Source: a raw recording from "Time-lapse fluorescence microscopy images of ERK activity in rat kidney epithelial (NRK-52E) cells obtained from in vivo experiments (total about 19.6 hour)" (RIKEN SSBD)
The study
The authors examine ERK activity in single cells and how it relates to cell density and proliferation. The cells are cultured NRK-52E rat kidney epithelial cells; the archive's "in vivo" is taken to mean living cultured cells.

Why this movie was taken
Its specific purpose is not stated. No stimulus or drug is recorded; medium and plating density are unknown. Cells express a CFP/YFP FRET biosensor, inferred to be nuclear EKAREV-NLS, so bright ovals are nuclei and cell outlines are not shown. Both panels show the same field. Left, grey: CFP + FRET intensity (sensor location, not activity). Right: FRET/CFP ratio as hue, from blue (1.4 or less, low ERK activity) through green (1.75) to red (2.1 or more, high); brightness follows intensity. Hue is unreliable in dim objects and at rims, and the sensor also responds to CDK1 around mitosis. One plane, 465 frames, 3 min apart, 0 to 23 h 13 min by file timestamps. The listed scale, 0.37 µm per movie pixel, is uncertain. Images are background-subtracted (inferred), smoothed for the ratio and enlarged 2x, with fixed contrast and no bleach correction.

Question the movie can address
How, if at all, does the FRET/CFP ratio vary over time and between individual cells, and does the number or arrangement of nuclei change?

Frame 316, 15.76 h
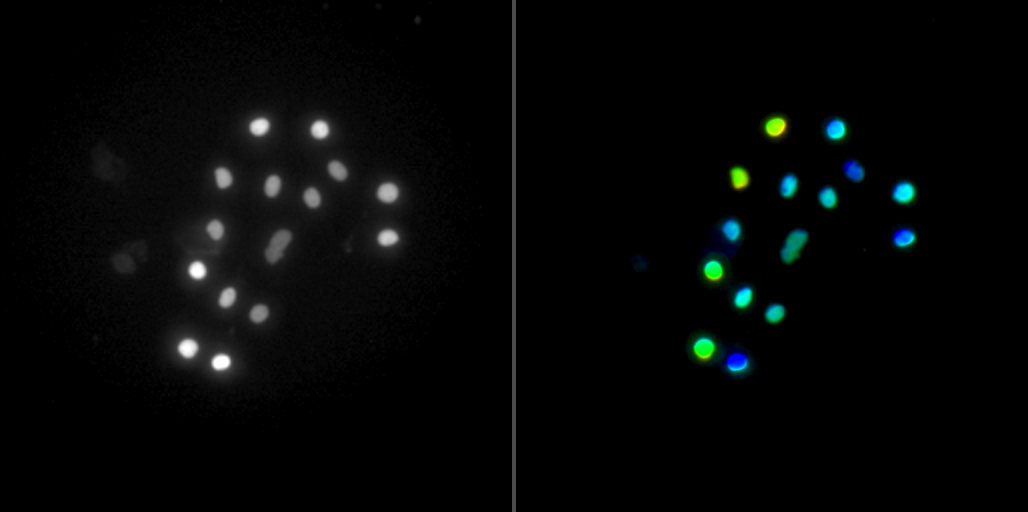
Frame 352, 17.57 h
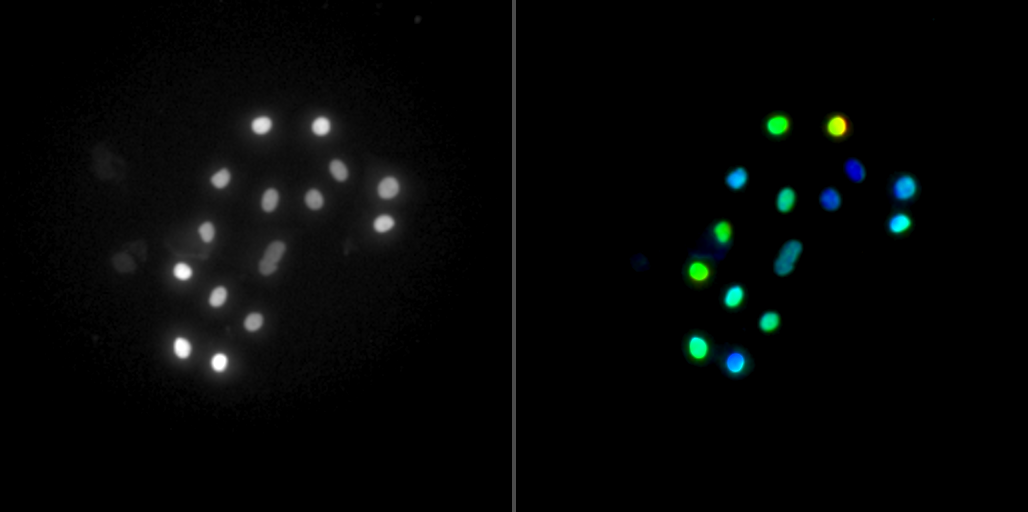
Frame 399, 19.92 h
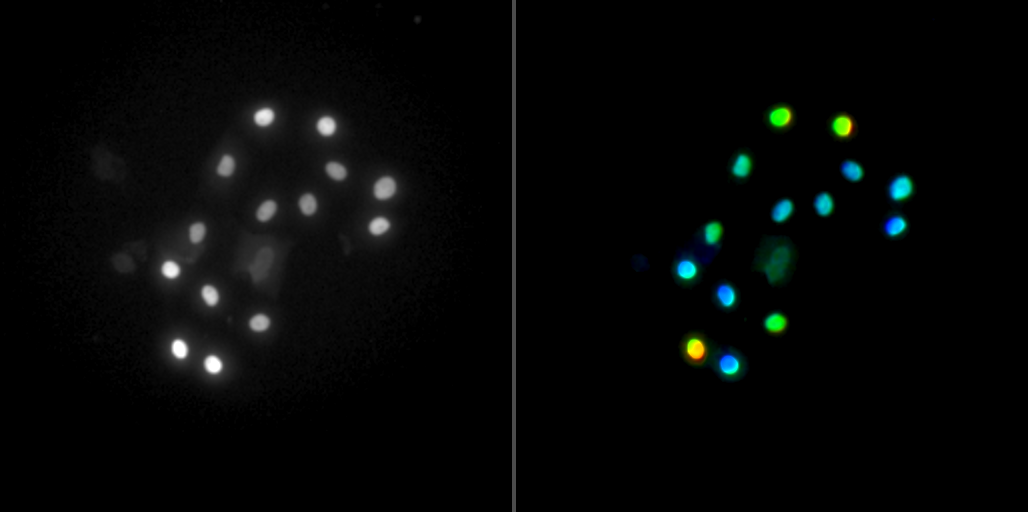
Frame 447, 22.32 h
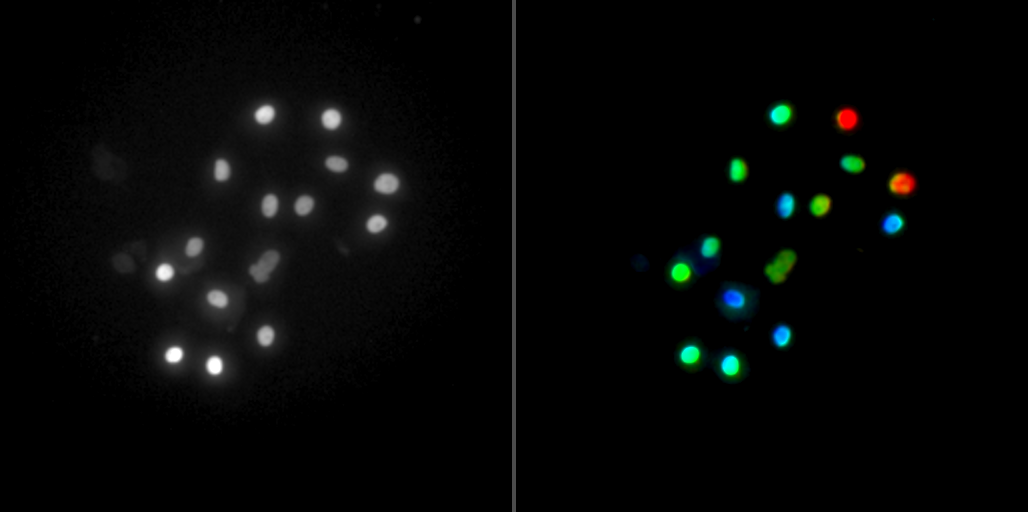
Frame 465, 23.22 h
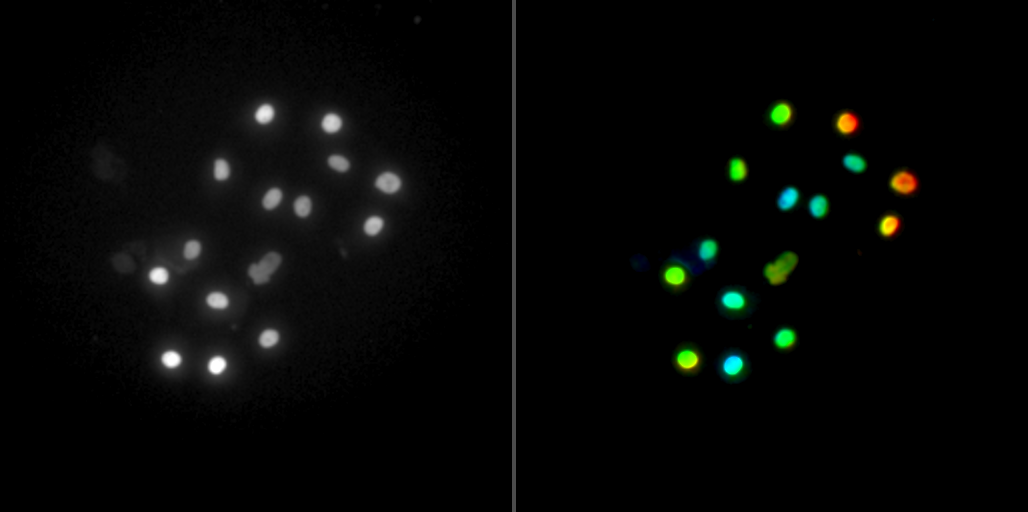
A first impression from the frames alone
Late ERK activity seems to split by lineage: the hottest cells are founders that never divided. Seen: tracing the 14 bright nuclei back gives four undivided founders and ten daughters of five mothers. At 23.22 h the three highest ratios (top-right, upper and lower right-edge) all belong to undivided founders, while the descendants are low to intermediate. The top two cells are also the hottest at 18.57 and 19.22 h, and the top-right and upper right-edge cells at 21.87 to 22.52 h. The split is not constant, because the upper right-edge founder is silent from about 15 to 20 h and the lower-left daughter is very high at 19.92 h. Background knowledge: ERK pulses are usually linked to cell-cycle entry. Inference: cells with the strongest late ERK may be arrested or slow-cycling, with signalling uncoupled from division, or about to divide after the recording ends. All four also lie along the upper and right margin, so position is fully confounded with lineage.

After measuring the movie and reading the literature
Cells that never divided often showed higher ERK
In one patch of rat kidney cells filmed for a day, three of the four bright cells that never divided had a higher average late ERK signal than all ten cells born from divisions, but two cells drive this, a fifth undivided cell in the middle does not share it, and crowding could explain it as well as division history.

First, what fails. The comparison the claim needs, undivided against divided cells at matched crowding, leaves no clear effect: the late founder excess falls to 0.045 ratio units (p=0.54), and the earlier one to 0.071 (p=0.12). There is no replicate, since the other movie is the same field, and no cell-cycle marker.

What is seen is real in the pixels. Tracking confirms four bright founders and ten daughters of five mothers. Over frames 341-465, 3 of 4 founders exceed all ten daughters, and 34 of 40 founder-daughter pairs favour the founder. The difference of 0.14 gives p=0.07 two-sided, none in medians. Two cells carry it: the top-right nucleus, high from about frame 340, and the upper-right one, silent for five hours and then high from about 411. The lower-right founder is hot in the last frame only through one brief pulse.

The pattern is not specifically late. It is strongest at frames 216-340, when all four founders exceed all five family averages (38 of 40 pairs, p=0.008), and then fades: only 6 of 21 sliding windows reach p<=0.05, all starting at frames 216-266. The baseline differs rather than pulse rate. Two mothers seen before mitosis were quieter than the founders, but by as little as 0.025.

A fifth undivided cell, dim and lobed in the middle of the patch, was left out of the original list. It beats only 5 of 10 daughters late, though all ten after frame 411. Its daughter-like level for much of the movie fits crowding better than lineage; its dimness makes its ratio less certain.

Crowding is thus the leading rival: ratio falls with labelled neighbours (rho -0.70), and density controls ERK pulses in this cell line according to a review of the source work. Against it, daughters on the outline are scarcely hotter than interior ones. The upper-right founder may also be abnormal, because its sensor repeatedly spilled out of the nucleus without division.

The source paper could not be opened. The nearest opened result is in keratinocytes, where high-basal, low-pulse cells did not divide; MCF10A work finds the opposite, higher ERK in dividing cells. What would be new is only a possible instance in one NRK-52E patch.

Verdict: partly confirmed observation; lineage, arrest and uncoupling are not supported here, though not disproved.

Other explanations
1. CROWDING OR POSITION (about 40%): evidence above. Coarse matching leaves founders higher at 2 neighbours (1.82 vs 1.69), 3 (1.69 vs 1.65, tiny) and 4 (1.71 vs 1.59), but with pooled 2-h blocks that are not independent. A linear xy adjustment kept a founder term (t=2.9), but treats 14 cells as independent, with 10 daughters. Neighbour count covers labelled cells only.
2. CHANCE (about 30%): late result rests on TR and UR; windows and metrics were picked after seeing data; 6 of 21 sliding windows, all overlapping.
3. LINK TO NOT DIVIDING OR CYCLE STATE (about 25%).
4. LOW ERK AFTER MITOSIS: daughters dip to 1.55 at 4-6 h of age and reach 1.60-1.64 later, so it may add to the earlier gap; the two mothers were also low. Not separable from family birth time.
5. UR NUCLEAR RUPTURE OR FAILED MITOSIS: the sensor spilled into the cytoplasm and returned without division at about frames 143-150, 160-170 and 195-206, with small later leaks. UR may be an unusual cell. The frame 411 rise has no large leak.
6. ABOUT TO DIVIDE: TR's nuclear area grew from about 140 to 194 px; untestable after frame 465. The two mothers were not markedly hot before mitosis.
7. PROCESSING (<5%): frames are not averaged or projected over time. Single-plane blur, fixed background subtraction and 2x smoothing could bias dim cells, chiefly the central one, whose ratio is therefore less certain. Clipping at 2.1 (14% of TR and UR frames) lowers, not raises, the founder mean; floor clipping at 1.4 raises daughters. The still-frame excerpt did exaggerate the effect, because the last frame caught LR's pulse.

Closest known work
PMC7395546 (passages opened), nearest. Human keratinocyte colonies with a FRET ERK sensor: high-basal, low-pulse cells did not divide; high-basal, high-pulse cells had a high probability of dividing. Same: raised baseline in non-dividing cells, separable from pulses. Differs: stem-cell states and hundreds to thousands of cells; here TL and TR pulse as often as daughters. Left as new: only a possible example in one NRK-52E patch, 4 or 5 undivided cells.
PMC9613772 (passages opened). MCF10A after growth factor: dividing cells have HIGHER ERK, the opposite direction.
PMC11150372 (passages opened). ERK/Akt time courses predict division; no founder-daughter comparison in the passages.
PMC6387119 (passages opened). Review of NRK-52E pulses and density.
PMC5988836 (abstract only). Sustained and pulse-like ERK modes in intestine.

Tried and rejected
Sample1 as replicate: same field. Pulse frequency: no difference. Sensor brightness, nuclear area and area growth: no correlation. Distance from the outline alone: rho -0.44, p=0.11. Family-inherited level: none. Shared founder wave: correlations -0.05 to 0.22. My earlier statement that every founder exceeds every family from frame 90 onward was wrong: it holds at 90-149 and 216-340, but at 150-215 TL (1.65) is below the NW/W2 family (1.67). A first attempt on the NW/W2 mother used wrong coordinates; repeated in a check. Two last searches were refused.

